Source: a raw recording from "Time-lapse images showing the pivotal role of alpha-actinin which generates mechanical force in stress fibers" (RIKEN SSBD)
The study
The authors reduce the actin crosslinker alpha-actinin in mouse C2C12 myoblasts with an shRNA against all four isoforms (knockdown, not knockout) and compare them with cells expressing a non-targeting shRNA. The dataset holds confocal movies of stress fibers, FRAP of GFP-actin, and migration movies.

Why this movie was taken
It is one of a set of single-cell migration recordings of knockdown and control cells, on glass or 2.3 kPa polyacrylamide gel. This one shows live knockdown cells, seeded sparsely on fibronectin-coated glass and grown overnight. Single panel; grey is phase contrast (Nikon BioStation IM, 37 C, 5% CO2), with no fluorescence, so neither alpha-actinin nor actin is labelled. 25 frames, 10 min apart, 0 to 240 min; 0.441 µm per pixel, field 353 x 265 µm. No stimulus or drug is recorded. Seven focal planes 2 µm apart were taken per time point; the single sharpest overall is shown throughout. Contrast is fixed, so bright halos can clip; drift and background are uncorrected. A whole-field brightness change is probably instrumental, and stationary blurred rings or shading probably out-of-focus material or optics (both inferred).

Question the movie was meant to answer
How, if at all, do alpha-actinin knockdown cells on glass move and change shape over 4 hours, for comparison with control cells and with soft gel?

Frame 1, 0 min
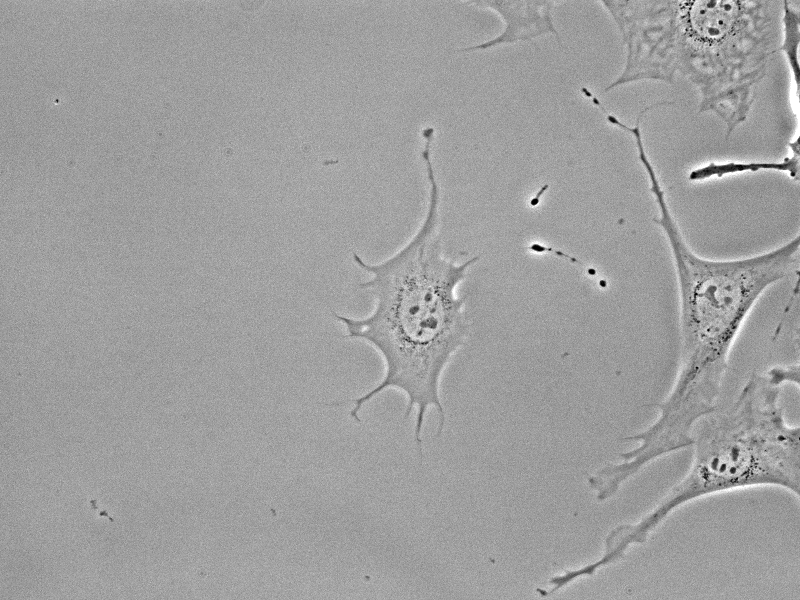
These C2C12 myoblasts grip fibronectin through integrin adhesions, which connect to actin and myosin II. In a crawling cell, actin polymerization pushes the front out, new adhesions hold it, and contraction pulls the body forward and peels off the rear. Alpha-actinin crosslinks actin filaments in stress fibers and helps link them to adhesions, so reducing it could alter how force is built, transmitted and released. The movie asks what that does to shape and movement on stiff glass, though without control cells here it cannot assign a cause.

The isolated cell is well spread and interphase, with a clear nucleus, dark nucleoli and a ring of perinuclear granules, probably vesicles or lipid droplets. Its edge bows inward between pointed tips, as expected when contractile tension pulls between discrete adhesions, and one long, knob-ended process looks like a tail that has not let go. No broad lamellipodium marks a clear front, so its direction is still unknown. The neighbors also stretch into long, thin extensions. One ends in a beaded strand resembling the cell-free beaded fragments nearby, which are probably membrane and cytoplasm left by earlier, incomplete tail retraction; the rupture itself is not seen.

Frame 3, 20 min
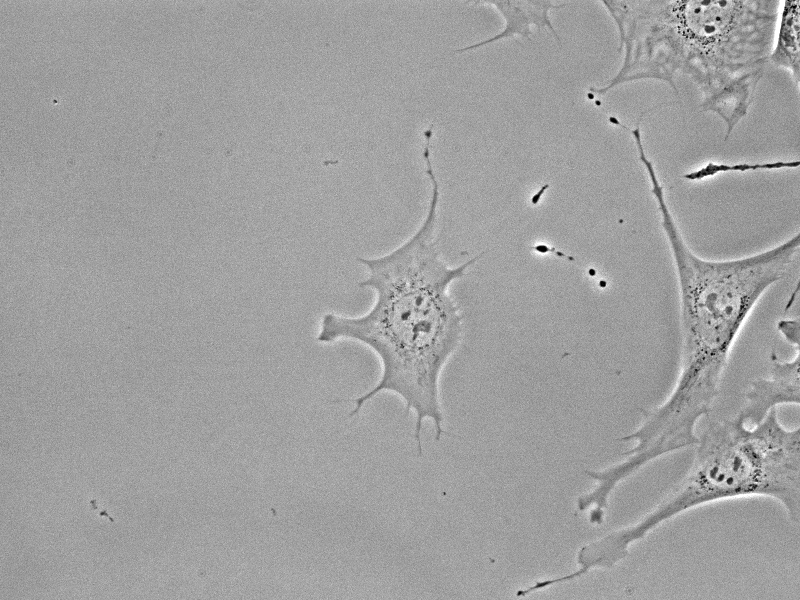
The isolated cell has started to favor one side. Two small neighboring points have been replaced by a single, broader process with a flared end about 8 µm further out, with most of the growth in the second 10 minutes. This probably reflects local actin polymerization spreading membrane between tips already attached. The nucleus has shifted only about 3-4 µm the same way, so this is a candidate front, not yet sustained migration.

The long process keeps its knob at the same spot while its outer part thins into beads. That fits a tail still anchored as its cytoplasm drains or its membrane becomes unstable under tension. The neighbor's beaded strand also sharpens into rounder beads joined by barely visible threads, supporting the incomplete-retraction reading, though separation is not proven.

The lowest neighbor spreads a fan at its tip by 10 min. By 20 min a thin strand reaches beyond a broad lamella set further back, so its protrusion is rapidly reorganizing rather than advancing steadily.

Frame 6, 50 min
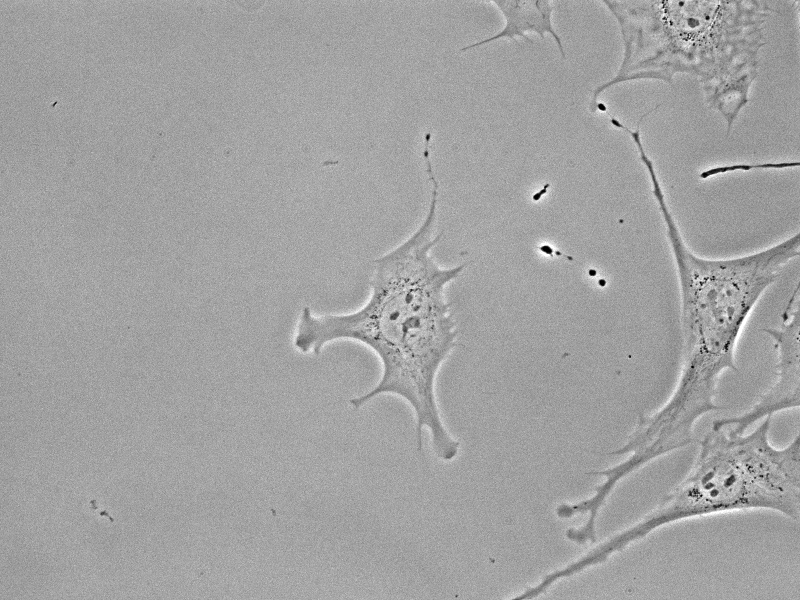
The isolated cell is now extending two fronts that pull in different directions. Its earlier process advances about 10 µm more and keeps a broad, changing end, while the nucleus follows about 4 µm, strengthening the candidate-front reading. From 30 min, however, the outer of two paired points on the lower side flares into a second process, extending about 10 µm away from the first, while its partner stays a thin spike. Actin assembly is probably driving both fronts, with neither yet dominant. The tail knob creeps only about 1 µm toward the cell as its strand thins, so protrusion is lengthening the cell more than moving it.

The lowest neighbor's lamella refills most of its thin strand within 10 min, falls back slightly, then passes out of view. The strand was therefore probably still attached and reused as a foothold. The cell above it advances a forked tip, with both branches ending in flares.

Two beads beyond that cell's upper process draw together and become one by 50 min, probably by fusion along a remaining membrane thread.

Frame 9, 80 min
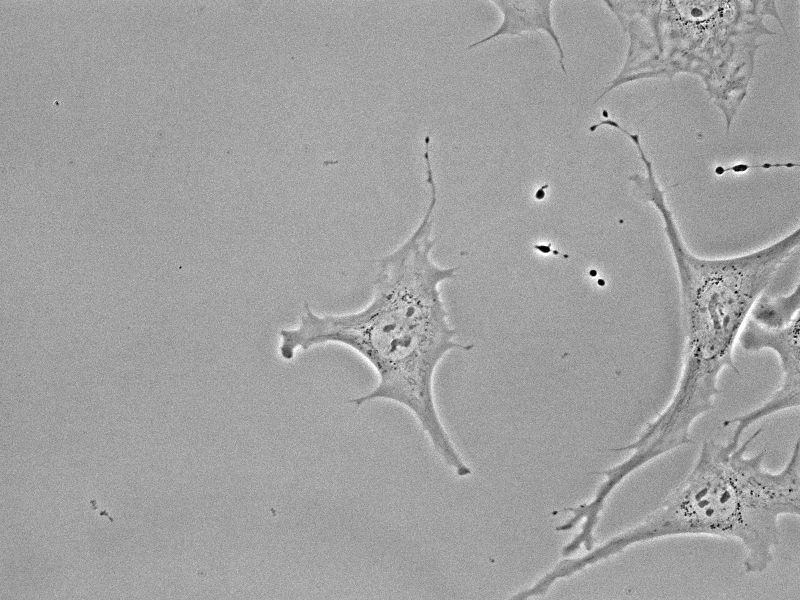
The isolated cell's nucleus has moved about 6 µm, mostly toward the second front and only slightly toward the first. The first front gains about 7 µm by 70 min, then stalls. The second advances about 10 µm, but its flared end narrows to a point and a side spike disappears, suggesting tension on a few adhesions now outweighs local spreading. The tail knob creeps only about 1 µm inward, while the base of its strand thins by nearly half and a swelling runs about 8 µm outward along it between 70 and 80 min. Cytoplasm is probably being redistributed along a tail that is still attached, and the cell still stretches more than it migrates.

The lowest neighbor opens a lamella from its smooth lower side at 60 min. This narrows at its base, then reaches about 20-25 µm by 80 min as the nucleus shifts the same way and the opposite edge becomes scalloped and spiky. Protrusion has probably shifted sideways from its long axis. The forked tip above swaps its flares for fine points, one branch retreating after 70 min.

A smooth strand at the field edge shortens and breaks into beads, showing directly how such strings form; membrane tension with lost cytoskeletal support is a likely cause.

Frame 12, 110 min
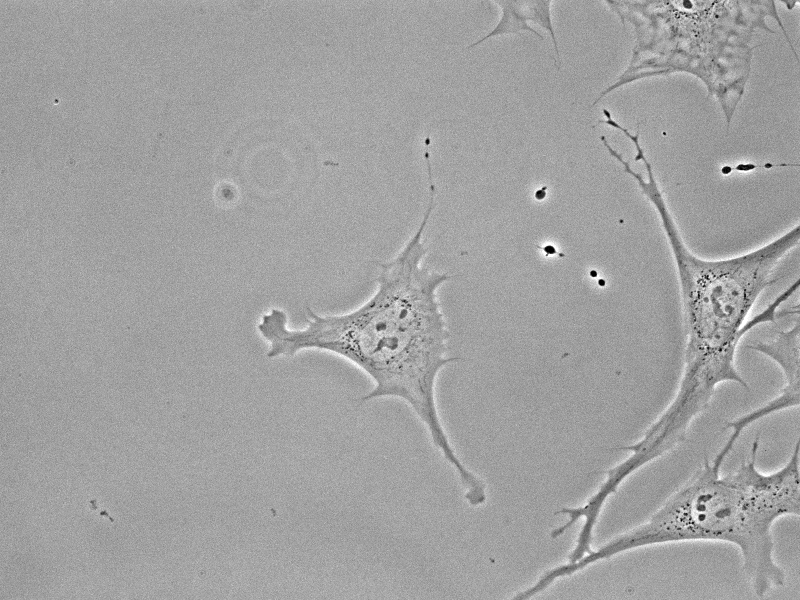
The isolated cell is still in a tug-of-war between its fronts, and renewed actin assembly probably drives both. The second front's pointed end flares again by 90 min and gains about 15 µm, while its shaft narrows. The first gains about 10 µm and opens a lobed lamella, each advancing fastest early. The nucleus shifts about 5 µm toward the first front, so extension still exceeds net travel. The tail knob creeps less than 1 µm while its strand keeps thinning: the outer part drains to a faint thread and the swelling on it shrinks to a small bead, so the outward flow did not restore the tail.

The elongated neighbor pushes a side lamella along its upper process until 100 min, then the lamella collapses into a thin, beaded strand. Its far tip stays anchored, probably because adhesion outlasts cytoskeletal support.

The lowest neighbor's sideways protrusion advances, slips back and advances again, about 10 µm net, and its nucleus follows and turns roughly 20°, perhaps through shifting cytoskeletal forces. Another cell's process reaches its opposite margin; phase contrast cannot tell contact from overlap.

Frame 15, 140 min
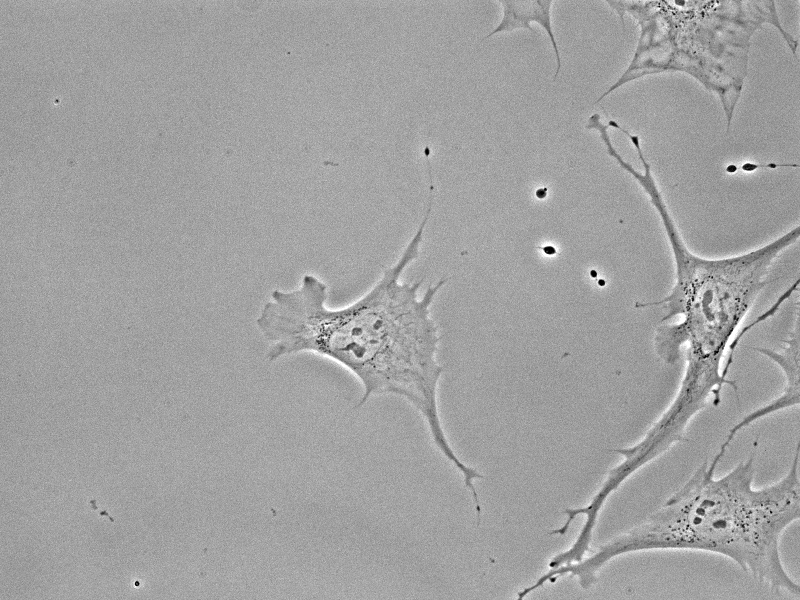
The isolated cell is now resolving its tug-of-war toward the first front. That front's leading edge barely advances, but its lamella spreads sideways and fills in the narrow neck, probably through sustained actin assembly, and the nucleus follows about 10 µm. The second front reaches 7-8 µm further by 120 min, then its flare falls back, leaving a thin, beaded strand. At the tail, two beads become one by 130 min, and this bead shifts about 3 µm toward the cell by 140 min. The tail may be starting to release, or cytoplasm may be flowing inward along the thread.

Beside the elongated neighbor's nucleus, another cell's process thins and extends roughly 30 µm along its margin. On its opposite side, thick-edged flaps appear from 120 min; one spreads into a fan and another thins to a strand. These may be its own lamellae or the other cell passing beneath.

The lowest neighbor's long process abruptly thins and beads by 140 min as its lower protrusion widens.

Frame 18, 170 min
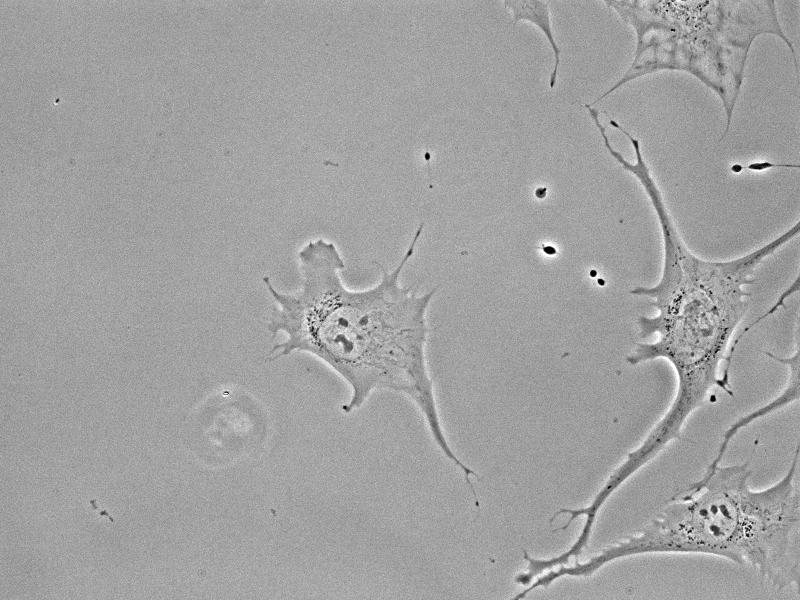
The isolated cell is now releasing its tail while its front turns. The tail knob is still being drawn about 2-3 µm toward the cell until 160 min. By 170 min the knob has stopped, the tail shaft has shortened about 9 µm, and no thread joins it to the knob, bead and short thread left behind. The link probably broke under tension between 160 and 170 min, though a thread too thin to see could persist. At the front, the lamella collapses into spikes from 150 min while one lobe extends about 16-18 µm and fans out by 170 min, almost perpendicular to the former direction. Actin assembly has probably shifted to that lobe. The nucleus still moves about 7 µm along the old direction, and the second front stays anchored.

The elongated neighbor replaces its flaps with three flared projections, and its nucleus shifts roughly 10 µm toward them and along the cell's axis as the opposite margin becomes notched. This favors the flaps being its own lamellae over a cell beneath. The process along its margin has no clearly visible link to its end bead at 160 and 170 min, yet the bead moves back toward the process, from about 11 to 7 µm away. A fine thread may therefore still connect them, and shedding is not established.

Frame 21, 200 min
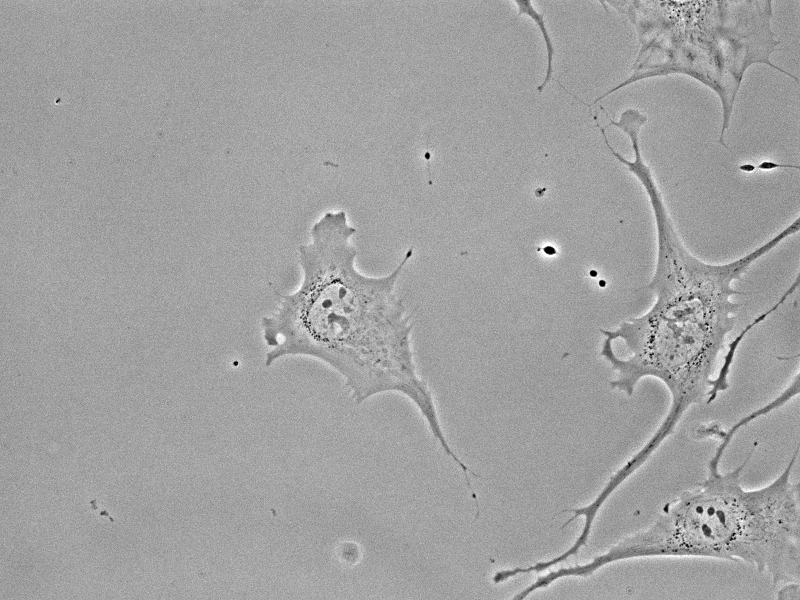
The isolated cell is committing to its new direction. The fan widens by 180 min, then advances about 11 µm as its base broadens, probably through continued actin assembly. The nucleus now follows by 10-12 µm and turns roughly 25°, so the cell body is joining the turn. The old front fills between its spikes without advancing. The tail stump shortens another 12 µm while its knob stays put and the small bead on the abandoned thread drifts about 2 µm away from the cell, strongly supporting the rupture reading. The adjacent flank and lower corner draw in, probably through contraction and adhesion release. The second front still holds, though its end bead slips about 4 µm toward the cell, so release is selective and gradual.

The elongated neighbor's middle projections advance about 12 µm and join around a gap, while the upper one retracts; its nucleus follows about 7 µm. At the end of its upper process, one branch of the fork reopens into a fan.

The process along its margin takes its end bead back: the bead meets the process tip by 180 min and is merged into it by 190. The bead was therefore probably still tethered by a thread too thin to see, and the cell retrieved it instead of shedding it. A thick swelling then travels down the strand and flares at its end by 200 min, probably cytoplasm and actin refilling it, so thinning is reversible.

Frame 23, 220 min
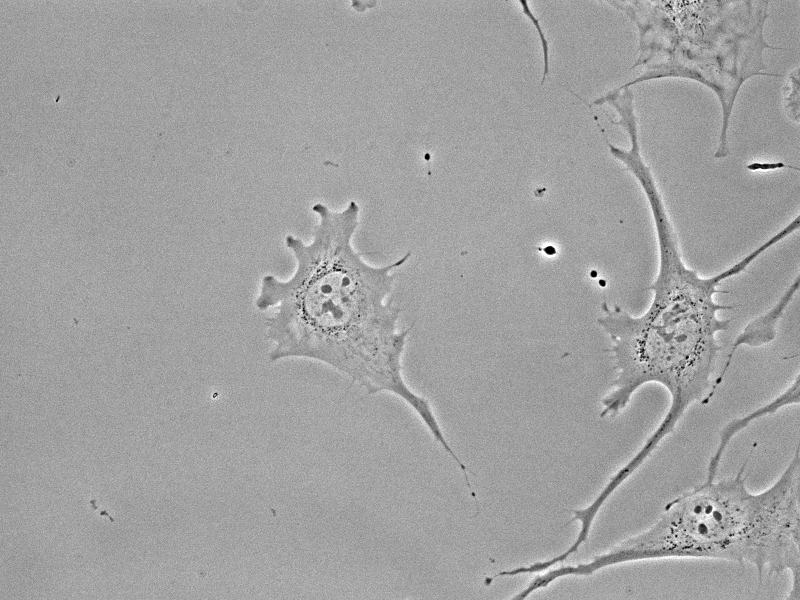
The isolated cell continues its turn, but its front is breaking up into separate lobes, and its former second front now behaves as a tail. Its fan reaches only about 4-5 µm further, but divides into two thick-tipped lobes. By 220 min two more lobes line the margin toward the old front, with deep arcs between them. Actin assembly is probably concentrated where adhesions hold, while tension bows the edge between them. The nucleus follows by about 5 µm, the opposite flank draws in and the rear narrows toward the still-anchored strand, so the body is moving ahead of its release. The small bead on the abandoned tail thread drifts about 4 µm further from the cell, as expected once nothing pulls it toward the cell.

The elongated neighbor closes its lamellar gap, first as the outer rim pulls in, then as membrane fills the rest. The fan on its upper fork reaches the upper cell's corner; contact and overlap look alike here.

The process along its margin thins to a beaded strand by 210 min, yet a new swelling travels roughly 15 µm toward the tip by 220 min. This repetition strengthens the refilling interpretation.

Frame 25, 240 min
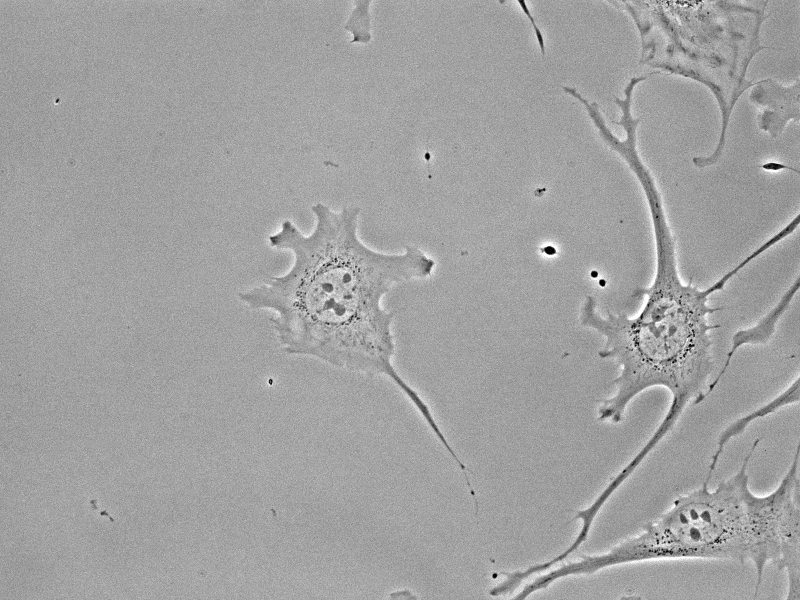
The isolated cell has reopened competition between protrusions, so its turn remains unsettled. A pointed projection on the former tail side broadens by 230 min, then extends roughly 11 µm with a thick, flared end, probably through renewed actin assembly. The upper lobes stall, one side lobe advances and its neighbor becomes a spike, while the nucleus barely moves. The rear still draws in as the anchored strand's shaft thins, so contraction continues without full release.

The elongated neighbor refills the beaded strand at its upper fork by 230 min and thickens it by 240, while the adjacent fan collapses. The strand therefore probably served as a ready path for regrowth. In the process along its margin, thick material reaches the tip by 230 min, then thins again.

Over 4 hours, these knockdown cells protrude and turn repeatedly, but release rears slowly and unevenly. Only comparison with controls can tie that to alpha-actinin loss.

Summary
These myoblasts move when actin-driven protrusion extends an edge, adhesions hold it, and contraction draws in the body and frees the rear. Here these steps are poorly coordinated, though actin, adhesions and force are inferred, not seen. The isolated cell extends two fronts by 50 min while a long tail stays attached, its end knob creeping about 11 µm inward by 160 min. By 140 min one front has a broad lamella, with the nucleus behind it, and the other is thinning. By 170 min the tail has no visible link to its knob, which then stays put, and a new lobe opens nearly perpendicular to the old direction. The body follows by 200 min, with the second front now a trailing strand, but another protrusion flares by 240 min. The nucleus ends roughly 40 µm from its start. The elongated neighbor trades side flaps for broad lamellae from 120 min as its nucleus shifts, while the lowest neighbor spreads sideways. Thin strands bead in several cells; some break, others refill, and one process takes back an end bead that had looked detached.

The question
Partly answered. Knockdown cells on glass do migrate: the isolated cell's nucleus makes a net displacement of about 10 µm per hour, by alternating fronts and turning rather than keeping one direction (0, 50, 140, 200 and 240 min). Its shape goes from many-pointed with a long tail, to two-fronted, to a broad lamella, to several lobes with one anchored strand. Tail release is uneven: one probably breaks between 160 and 170 min, while the other holds to the end as its end bead slips about 9 µm. The neighbors' nuclei also move roughly 25-30 µm. Two control recordings on glass from the same dataset show competing fronts and beaded strands too; in one, a beaded tail stays attached for 4 hours and refills as swellings move along it. Four control nuclei moved about 8-40 µm net. These behaviors are therefore not peculiar to knockdown, and so few cells cannot show a difference in rate. Other work finds that alpha-actinin depletion speeds actin and myosin flow along stress fibers and softens them [PMC11347286], but this movie does not report that. Only one cell stays whole and separate in view, and soft gel was not compared, so neither alpha-actinin loss nor stiffness can be assigned as the cause.

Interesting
1. Ends of the isolated cell exchange roles. Its second front becomes the trailing strand (50-200 min), and the projection flaring at 240 min probably grows from the retracted tail stump. Polarity may be reassigned locally as tension falls. The first switch is clear; the second is moderately sure. Test: image a Rac sensor and paxillin while cutting tails by laser.

2. Beaded strands can refill and regrow. The elongated neighbor's upper fork does so by 240 min, and the nearby process reclaims its end bead by 180-190 min before swellings travel along it. Residual adhesions and membrane may store a route for later protrusion. A control cell's tail refills too, so this does not require the knockdown. Refilling is fairly sure, its mechanism is not. Test: label membrane, actin and microtubules, then inhibit Arp2/3 or microtubules.

3. A cell-free fragment between the isolated cell and the elongated neighbor rounds up by 140 min, then loses more than half its contrast between 170 and 180 min while the fragments beside it keep theirs, leaving a pale remnant. So abrupt a loss suggests it lysed or leaked, as vesicles left on retraction fibers can [PMC9786993]; flattening or partial detachment is possible. The change is clear, lysis is a guess. Test: image membrane and soluble cytoplasmic dyes at short intervals, in control cells too.

